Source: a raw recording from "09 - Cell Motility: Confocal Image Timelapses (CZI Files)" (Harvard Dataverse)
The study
Live cells carrying a constitutive red reporter were imaged hourly in hydrogels (3D culture inferred) under three conditions, Control, Stiff and CondMed, with three gels each and three fields per gel, in four sessions. Species, cell type and gel composition are not stated.

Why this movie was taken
It is one of many routine recordings for cell tracking. Condition CondMed (inferred: conditioned medium), gel 2, field 3. Two panels show the same 639 µm field (about 1.07 µm/pixel; 10x/0.30 confocal). Left, grey: red reporter, maximum projection of 27 planes (nominal step 5.67 µm). Right: the same signal in red over brightfield, middle plane only, used to track gel drift. Ten frames, 1 h apart, labelled hours 15-24; what hour 0 marks and treatment timing and dose are unknown. Contrast is fixed within the movie; gamma is 0.65 and the brightest parts saturate. Drift is uncorrected, so motion shared by the whole field is gel or stage drift. Cells may brighten or fade by changing depth. Brightfield includes objects outside the imaged depth; lack of red does not mean lack of reporter. Large round outlines are unidentified.

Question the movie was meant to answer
Do the labelled cells move or change shape over these hours, and how, once shared drift is discounted?

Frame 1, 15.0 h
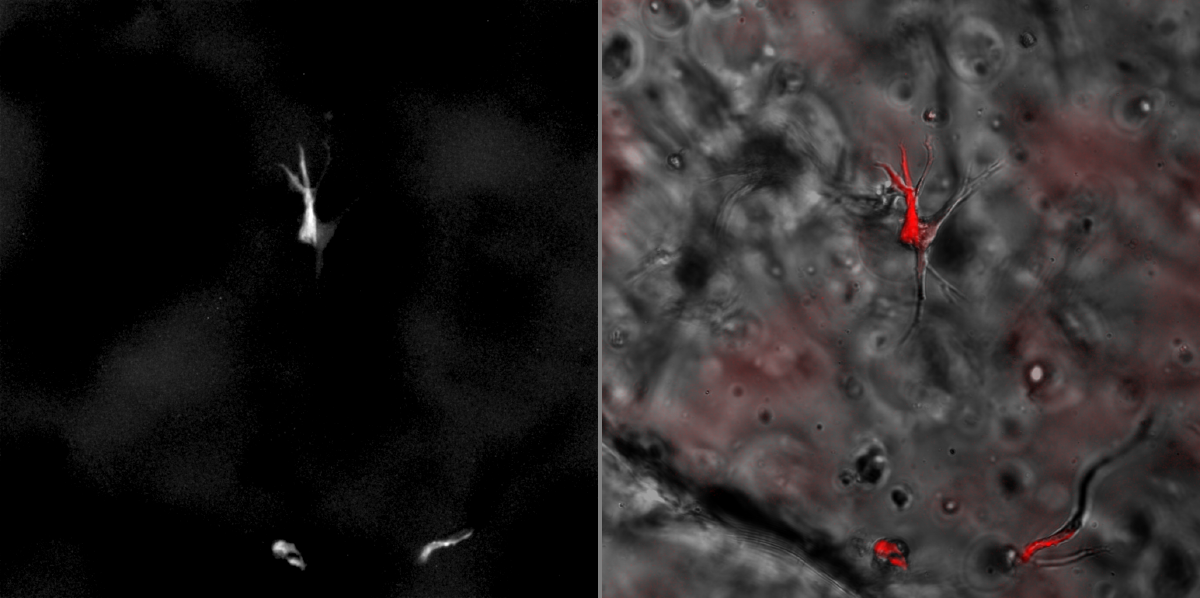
Cells embedded in a hydrogel, probably in 3D, are being followed to see whether they migrate or remodel under what is inferred to be conditioned medium, which would carry factors secreted by other cells. In other 3D matrices, spread cells extend actin-driven protrusions, grip through adhesions and pull with myosin. Where the mesh is finer than the cell, they must also cleave it, squeeze through or follow existing gaps, so tips often probe for hours while the body barely advances. The constitutive reporter shows cell shape, not signalling activity.

At 15 h the cells are already in different states. The brightest has a compact body and a forked arbor about 110 µm long overall, suggesting it has found room and anchorage to extend. Against its base lies a much dimmer body whose long branches show mainly in brightfield; it is probably a second, weakly expressing cell, though a thin part of the same cell is possible. Near the lower edge, one labelled cell is compact and irregular, perhaps poorly spread, retracted or dying. Another is elongated, aligned with a longer brightfield process that continues beyond its reporter signal, so it may be following a neighbour or a track. One frame cannot show which protrusions are growing or retracting.

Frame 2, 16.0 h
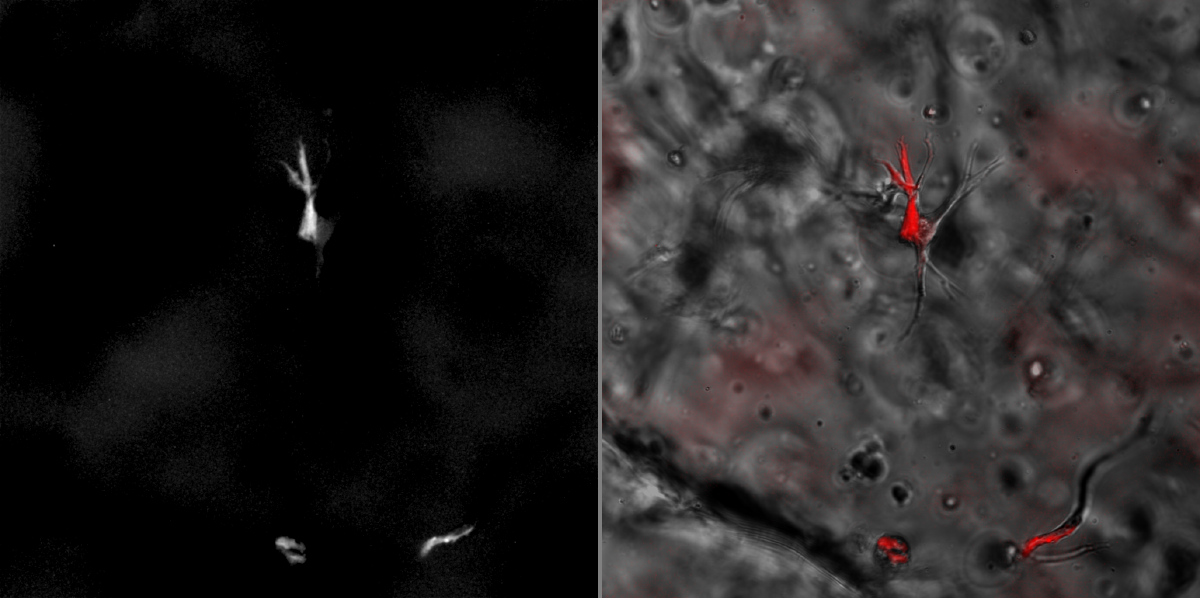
Over this hour the branched cells remodel without moving their bodies. The brightest cell's base shifts only with the whole gel, which drifts by about 4 µm, but the waist between its body and its fork loses about two thirds of its reporter and looks slimmer in brightfield. Cytoplasm there has probably thinned, perhaps squeezed by cortical contraction, while the arbor beyond stays filled. Its dim neighbour also stays put, and the side tine on its long branch, pointing away from the pair, now shows about 15 µm farther. This could be a new actin-driven extension, although a branch tilting into the single brightfield plane would look similar.

The compact cell changes most: its lopsided, tailed reporter signal becomes two lobed bands around a dark cleft, within a rounded outline. It has reshaped in place, perhaps through cortical contraction, blebbing or a vacuole; one interval cannot distinguish these from dying. Nearby, an unlabelled cluster of dark round bodies also rearranges its lobes, possibly a blebbing or fragmenting cell. The elongated cell holds its length and alignment, so it has not visibly advanced along its apparent track.

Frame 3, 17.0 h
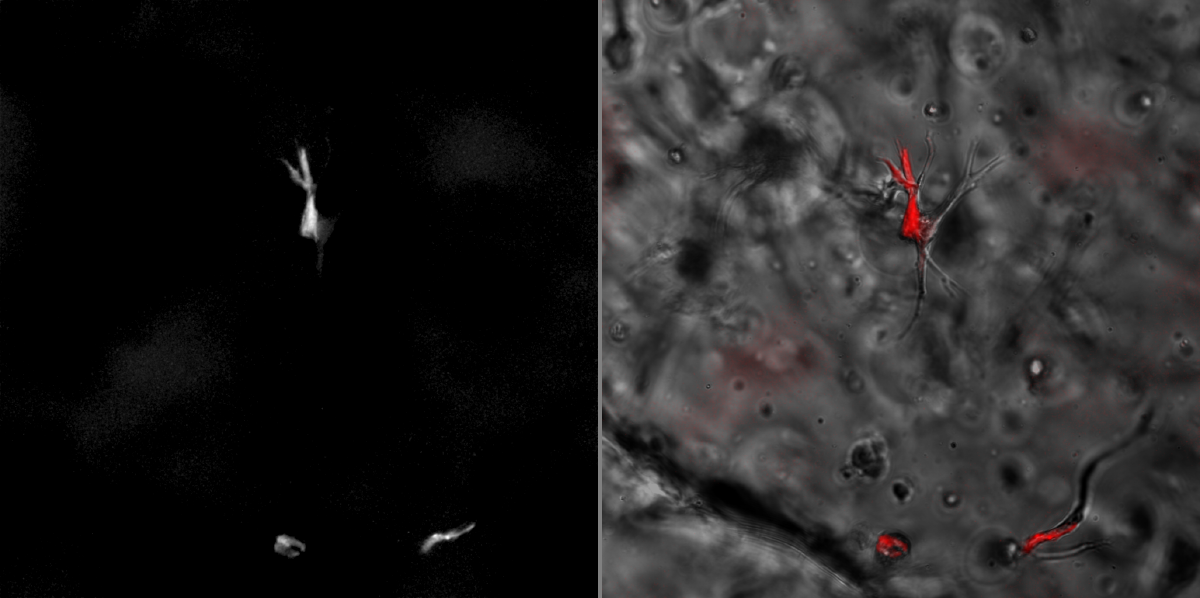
The branched cell stays anchored and turns over its tips rather than travelling. Relative to the gel's shared drift of about 3 µm, the longer arm of its arbor pulls back: the thick part shortens by only about 3 µm, but its thin leading filaments withdraw by roughly 6-10 µm in reporter and brightfield alike, leaving one spike splayed to the side. This fits local loss of actin support or weak tip adhesion, though a tilt in depth could also shorten it. Its dim neighbour's branches persist, including the fork seen last hour, which favours a real branch over a momentary focus effect. That neighbour's reporter looks fainter, but diffuse signal dims across the field too, so this need not be lost expression.

The compact cell reshapes again without leaving its place: its separate bands join at one end into a C around a dark notch that opens to the side. Reversible cortical contraction or a changing vacuole could do this; dying remains possible. The unlabelled cluster nearby loses the sharp borders between its dark bodies without becoming smaller, through blebbing or a change of focus. The elongated cell keeps its length and position along its track.

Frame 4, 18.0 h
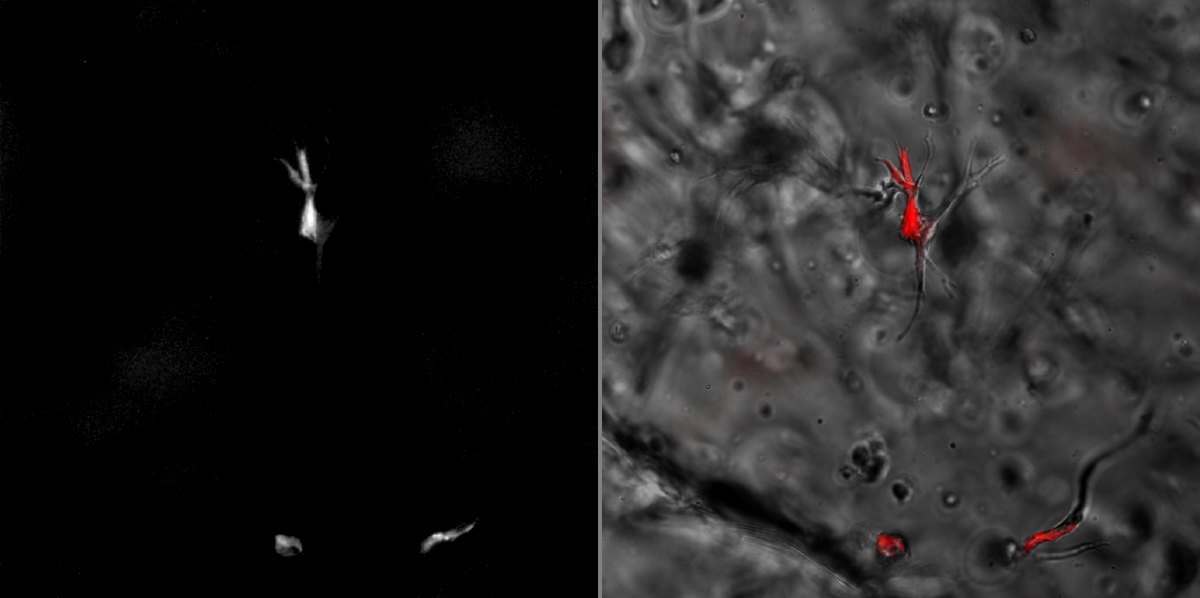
The branched pair stays anchored for a third hour, with hardly any change beyond the gel's drift. The bright cell's base, main tip and side tip all hold within the measurement error of a few micrometres. Long processes that neither advance nor collapse suggest adhesion and tension in balance, perhaps because the surrounding mesh blocks the body. The dim neighbour keeps its long branches and fork, supporting stable arms.

The compact cell's dark notch shrinks again as reporter closes in around it, still in place. A closing vacuole or cortical reshaping fits, and dying is not excluded. The unlabelled cluster again shows separate round bodies, so its blurred borders last hour were probably a brief focus change or reversible blebbing. The elongated cell keeps its alignment and shows no clear advance. Diffuse signal and labelled cells dim further together, and they do so over the same hours in a control gel, so the cause is more likely imaging conditions than anything these cells are doing.

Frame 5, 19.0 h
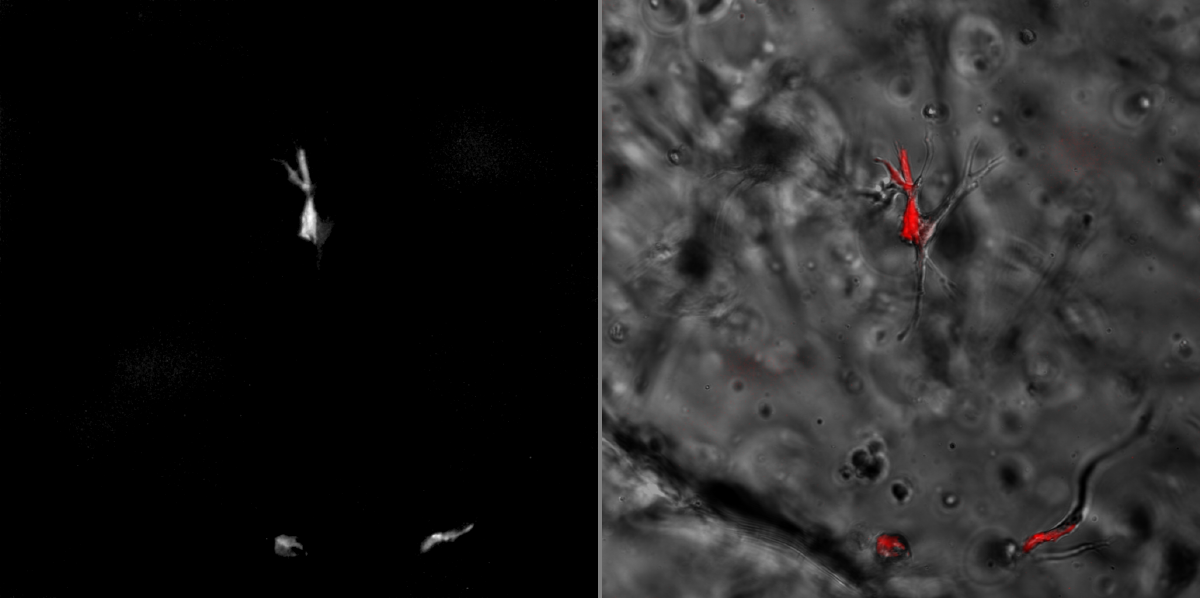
The branched pair stays anchored and remodels only at its ends, with shared drift of about a micrometre or less. The bright cell's base and both tips hold within measurement error. The dim neighbour keeps its fork, while the far end of its opposite process bends more sharply and looks thicker. Slack, local retraction or a tilt in depth could do this; because the tip itself has not moved, withdrawal of the whole process is unlikely.

The compact cell again redistributes its reporter in place, now showing uneven patches and a small detached spur at the edge of its rounded outline. Since its dark notch does not simply keep filling, continuing cortical or vacuolar reshaping fits better than steady vacuole closure; dying remains possible.

The elongated cell neither advances nor retracts: its labelled front holds to within about 2 µm. Only a speck at the detection limit beyond that front is lost, as the whole field dims.

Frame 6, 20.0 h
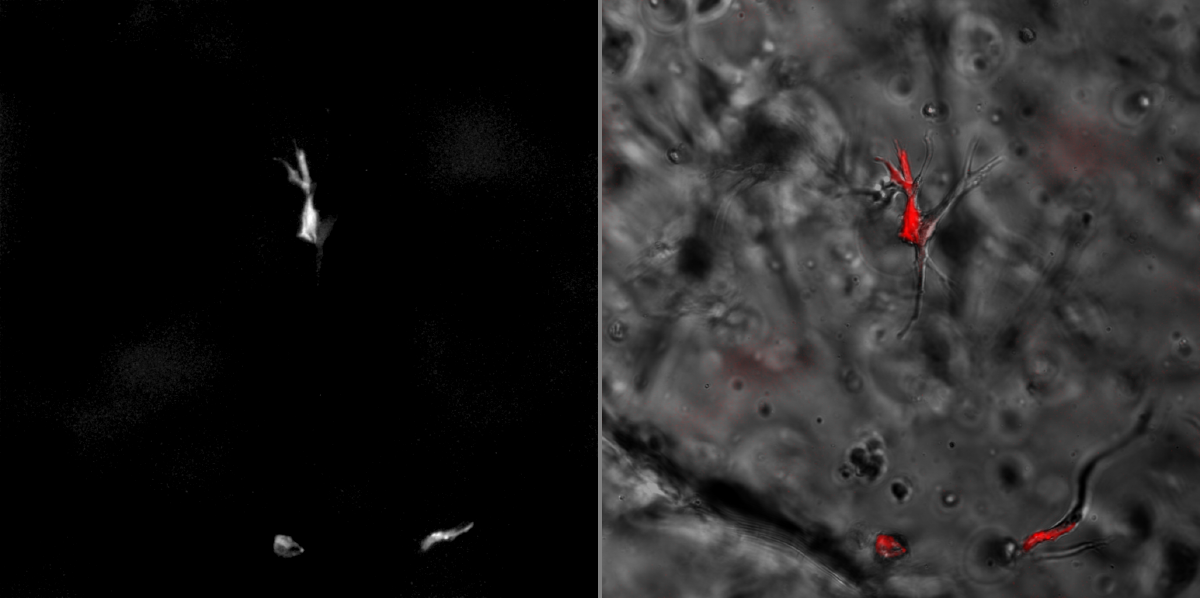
The branched pair stays anchored for a fifth hour and changes only at its ends, with shared drift of about a micrometre. The bright cell's base and side tip hold, while the thin spike beside its main tip shows perhaps 2 µm farther out. That could be slight extension, but reporter signal rises across the field and could simply reveal more of it. The dim neighbour's fork persists. Its opposite process is straighter along the shaft and kinks nearer an unmoved tip, as if slack is being taken up against a fixed anchor, though tilt is possible.

Labelled cells recover signal together with the diffuse background, which argues against bleaching as the main cause of the earlier dimming; focus or other imaging conditions fit better. The elongated cell's front stays where it was as signal recovers.

The compact cell tapers to a point: its spur is now joined to the body by thin arms that enclose the dark notch, and ends in a bright bead. Cytoplasm has flowed or been squeezed into that tip, still without the cell moving. The unlabelled cluster keeps its separate lobes.

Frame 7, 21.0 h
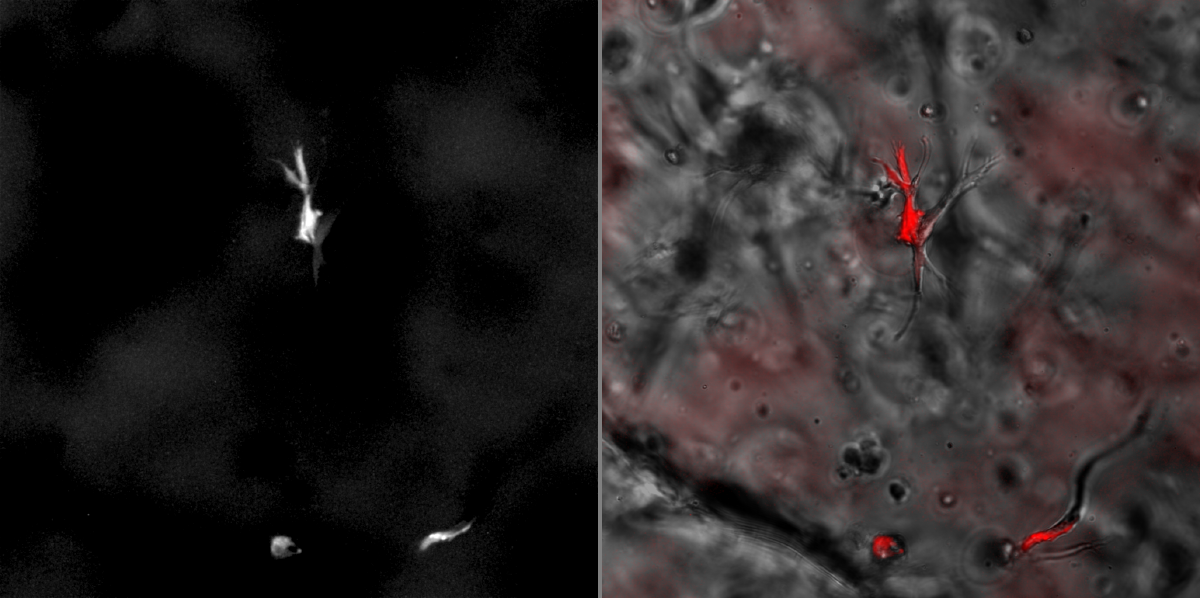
The branched pair remains anchored for a sixth hour, but its two bodies now change shape against each other. The bright cell pushes out a short, strongly labelled shoulder, about 8 µm long, on the side facing its neighbour. The neighbour narrows there, and a gap opens between them as its flat, triangular body draws out toward its long forked branch. The crotch between its opposite process and side branch also moves about 10 µm outward, as if the two arms were webbing or zipping together under tension. Shared drift is only about 2-3 µm, so these are real changes of form, although a tilt in depth could add to them. The opposite process curves smoothly where it had kinked, with little change at the tip, again suggesting a flexible arm held near its end. Reporter and diffuse signal rise strongly across the field, so the neighbour's clearer labelling need not mean more expression.

The compact cell's main body rounds up in place, while its dark notch widens and the bright bead persists at the tip as the thin arms to it fade; cortical contraction, a vacuole or dying still fit. The elongated cell neither advances nor retracts clearly.

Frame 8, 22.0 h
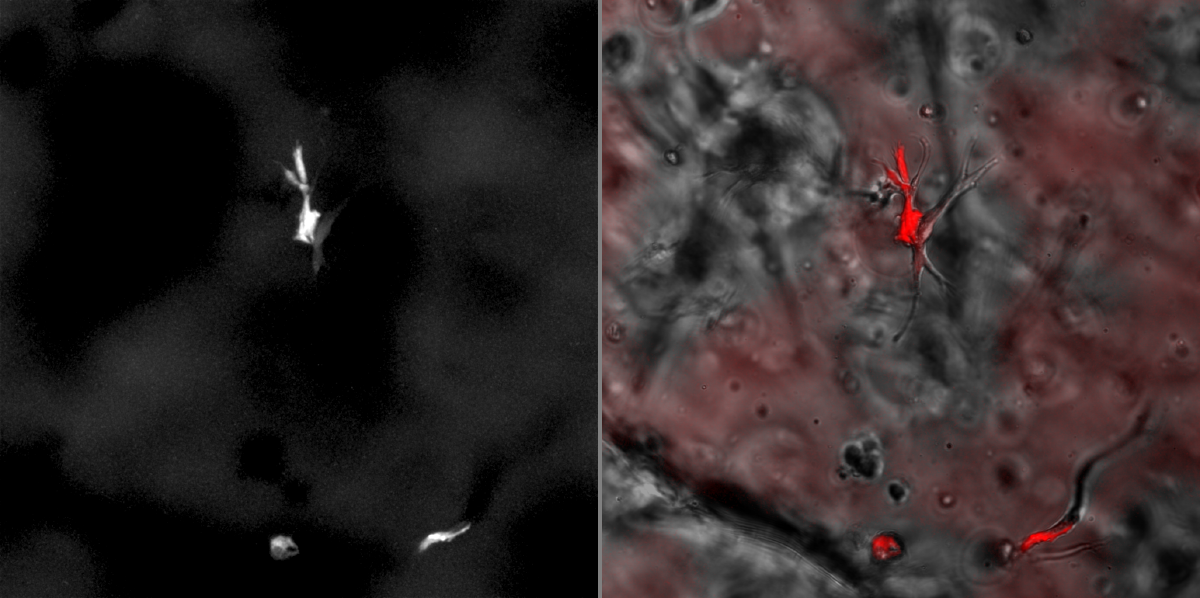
The branched pair holds its anchorage for a seventh hour, with drift of only about 1 µm, while the dim neighbour shifts its cytoplasm between arms. Its labelled stretch shortens by roughly 13 µm along the opposite process, where the shaft also looks paler in brightfield, yet reporter reaches about 15 µm farther along the forked branch and the body becomes a spindle. The process keeps its end nearly where it was, so that arm has not withdrawn; its cytoplasm has probably thinned and moved toward the other pole, though a tilt through the imaged depth could mimic this. The fork persists. The bright cell keeps its new shoulder, the end of its side arm thins in reporter and brightfield, an early sign of retraction, and the faintly labelled process beside its arbor now curls over at the tip.

The compact cell loses its terminal bead and its notch partly closes, still reshaping in place. The elongated cell's front holds.

Diffuse signal rises again, with the unlabelled cluster and the elongated cell's track standing out as dark shadows. This suggests background light blocked by these structures, not new expression; labelled cells in a control gel brighten over the same hour. The cluster keeps its separate lobes.

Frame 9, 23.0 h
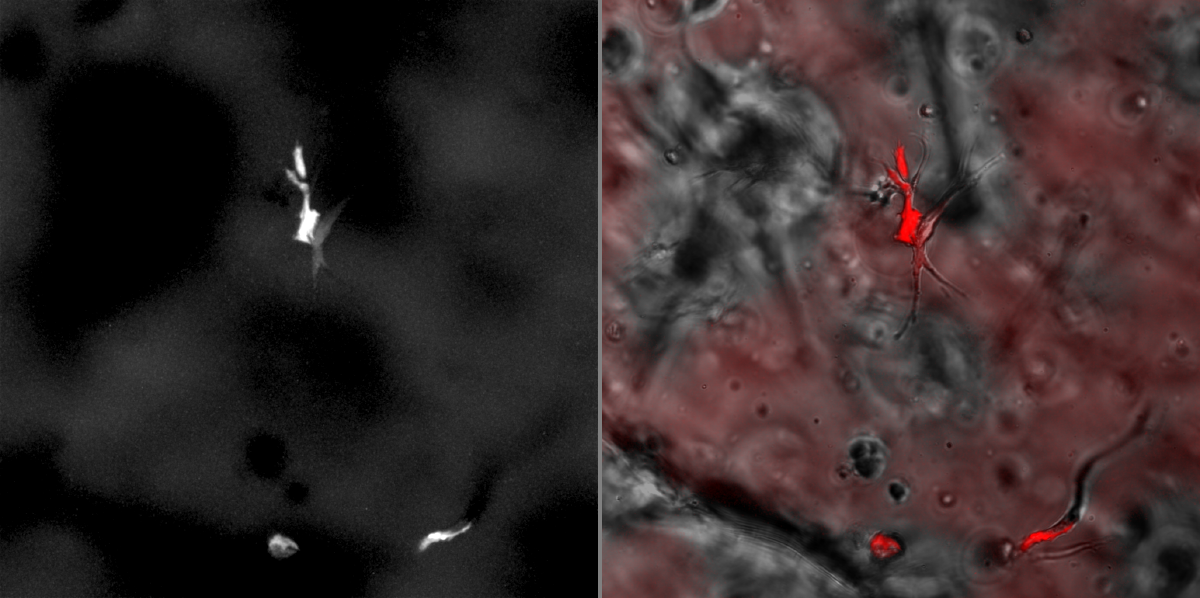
Something now does migrate beside the anchored pair: a large, out-of-focus dark body, probably a cell that is unlabelled or outside the imaged depth, moves about 45-50 µm in this hour while the gel hardly drifts. It had sat next to the pair with a trailing extension behind it; that tail is gone, and the body has moved along the line of a long dark process ahead. This resembles the body translocation and rear release of fibroblasts in synthetic gels (PMC3857815), though its depth and identity are unknown.

The branched pair stays in place while the bright cell changes its arbor. Its side arm shortens by roughly 10-15 µm in reporter and brightfield, and reporter at the root of its main arm drops by about 60% although the arm itself stays bright. A local pinch of cytoplasm fits, since brightfield shows no clear break. The dim neighbour's side branch looks straighter, but its tip reaches only where it lay at 15-17 h; the shadow that covered it has moved away. Reporter returns to about 10 µm of the neighbour's opposite process, which kinks again near an unmoved tip.

The compact cell becomes more angular with its notch reduced, still in place. The elongated cell's front holds.

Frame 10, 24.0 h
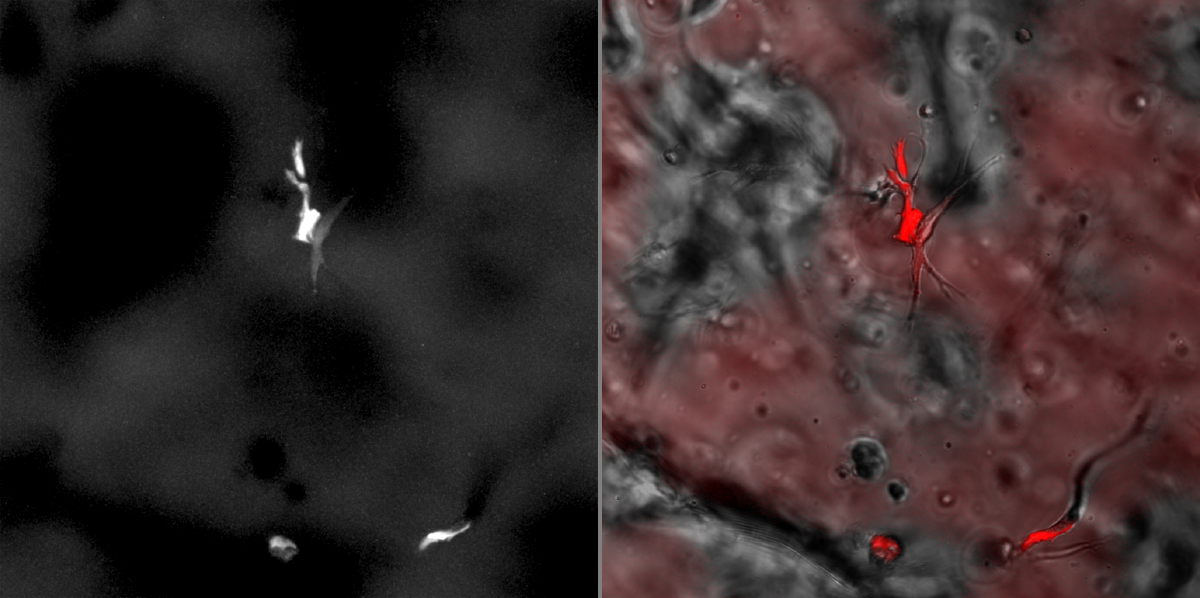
The dim neighbour now appears to pull in the arm that had flexed around a steady tip. The far segment beyond the kink is gone, the tip ends about 15 µm from its former position, and the process is straighter and roughly 10 µm shorter, with almost no shared drift. Probably a distal adhesion released and tension drew the arm in. Reporter shows a small bead at a swelling the shaft already had, well short of the tip, so it is no independent sign of withdrawal. The end is blurrier, so tilt out of focus could explain part of the loss. If real, the tip's anchor was only temporary. Its other arms hold.

The bright cell's main tip reaches perhaps 4-5 µm farther while its base stays put. The gap in reporter at that arm's root persists and the side arm stays short, so last hour's pinch and retraction were not momentary. The dark out-of-focus body moves on by about 20 µm, more slowly, along the same line. The compact cell becomes more rounded and lobed in place, and the elongated cell holds. Across these nine hours, the labelled cells remodel without clear body migration, although a body that is unlabelled or out of the imaged depth does move; the cause and any conditioned-medium effect remain untested here.

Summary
Cells in a hydrogel, probably in 3D, extend arms, anchor them and pull. In other matrices, actin drives extension, adhesions and myosin carry the load, and a fine mesh can hold the body back while tips probe; fibroblasts in synthetic gels concentrate vinculin at their tips (PMC3857815). That fits the branched pair here: both bodies stay anchored from 15 to 24 h while their form changes. The bright cell's waist thins by 16 h, its main arm's filaments pull back at 17 h, a shoulder grows toward its neighbour at 21 h, and by 23 h its side arm has shortened by roughly 10-15 µm while its main arm is pinched at the root. The dim neighbour's fork deepens by 16 h and persists; its triangular body becomes a spindle at 21-22 h. Its opposite process kinks, curves and kinks again around a steady tip, then appears to withdraw at 24 h, though defocus could exaggerate this. The compact cell repeatedly redistributes its reporter in place. The elongated cell keeps its alignment and front. Beside the pair, a dark out-of-focus body, unlabelled or outside the imaged depth, moves about 65 µm between 22 and 24 h.

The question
The movie answers this partly. Labelled cells change shape but show no clear body migration: after discounting shared drift, at most about 4 µm in an hour, the bodies hold their places from 15 to 24 h. Reshaping is clearest in the compact cell (15-17 and 20-24 h), the bright cell's shoulder and side arm (21 and 23 h), and the dim neighbour's fork (15 to 17 h), body (21-22 h) and opposite process (24 h). Smaller tip changes are near the measurement limit. The gel does not hold everything still, since the dark body travels, but its depth and identity are unknown. Reporter dims to about 19-20 h and then brightens throughout; a control gel does the same, so brightness here does not report expression. Slow movement, or movement in depth, could be missed. With few labelled cells, the movie cannot show how these changes were driven or whether conditioned medium affected them.

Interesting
First, the dark body stays beside the pair for seven hours, then moves about 45-50 µm in one hour and 20 µm in the next, losing a trailing extension as it goes. This could be a cell releasing its rear, where RhoA-driven contraction can produce rapid retraction in other 3D matrices (PMC6863396). Confidence is high for movement, low for the cause. A membrane dye for all cells, imaged every few minutes through the full depth, would test it.

Second, the dim neighbour's process flexes around a steady tip for hours, then seems to shorten. This could be a temporary adhesion releasing under tension. Confidence is moderate for shortening, low for the cause. An adhesion marker and beads in the gel, with and without myosin inhibition, would test it.

Third, the compact cell changes reporter pattern nearly every hour without spreading: a dark notch shrinks, widens behind a bright bead, then fills. It could be a live, contractile cell, a vacuolated cell or a dying one. Confidence is high for reshaping, low for its state. Viability, caspase and membrane markers would separate these.

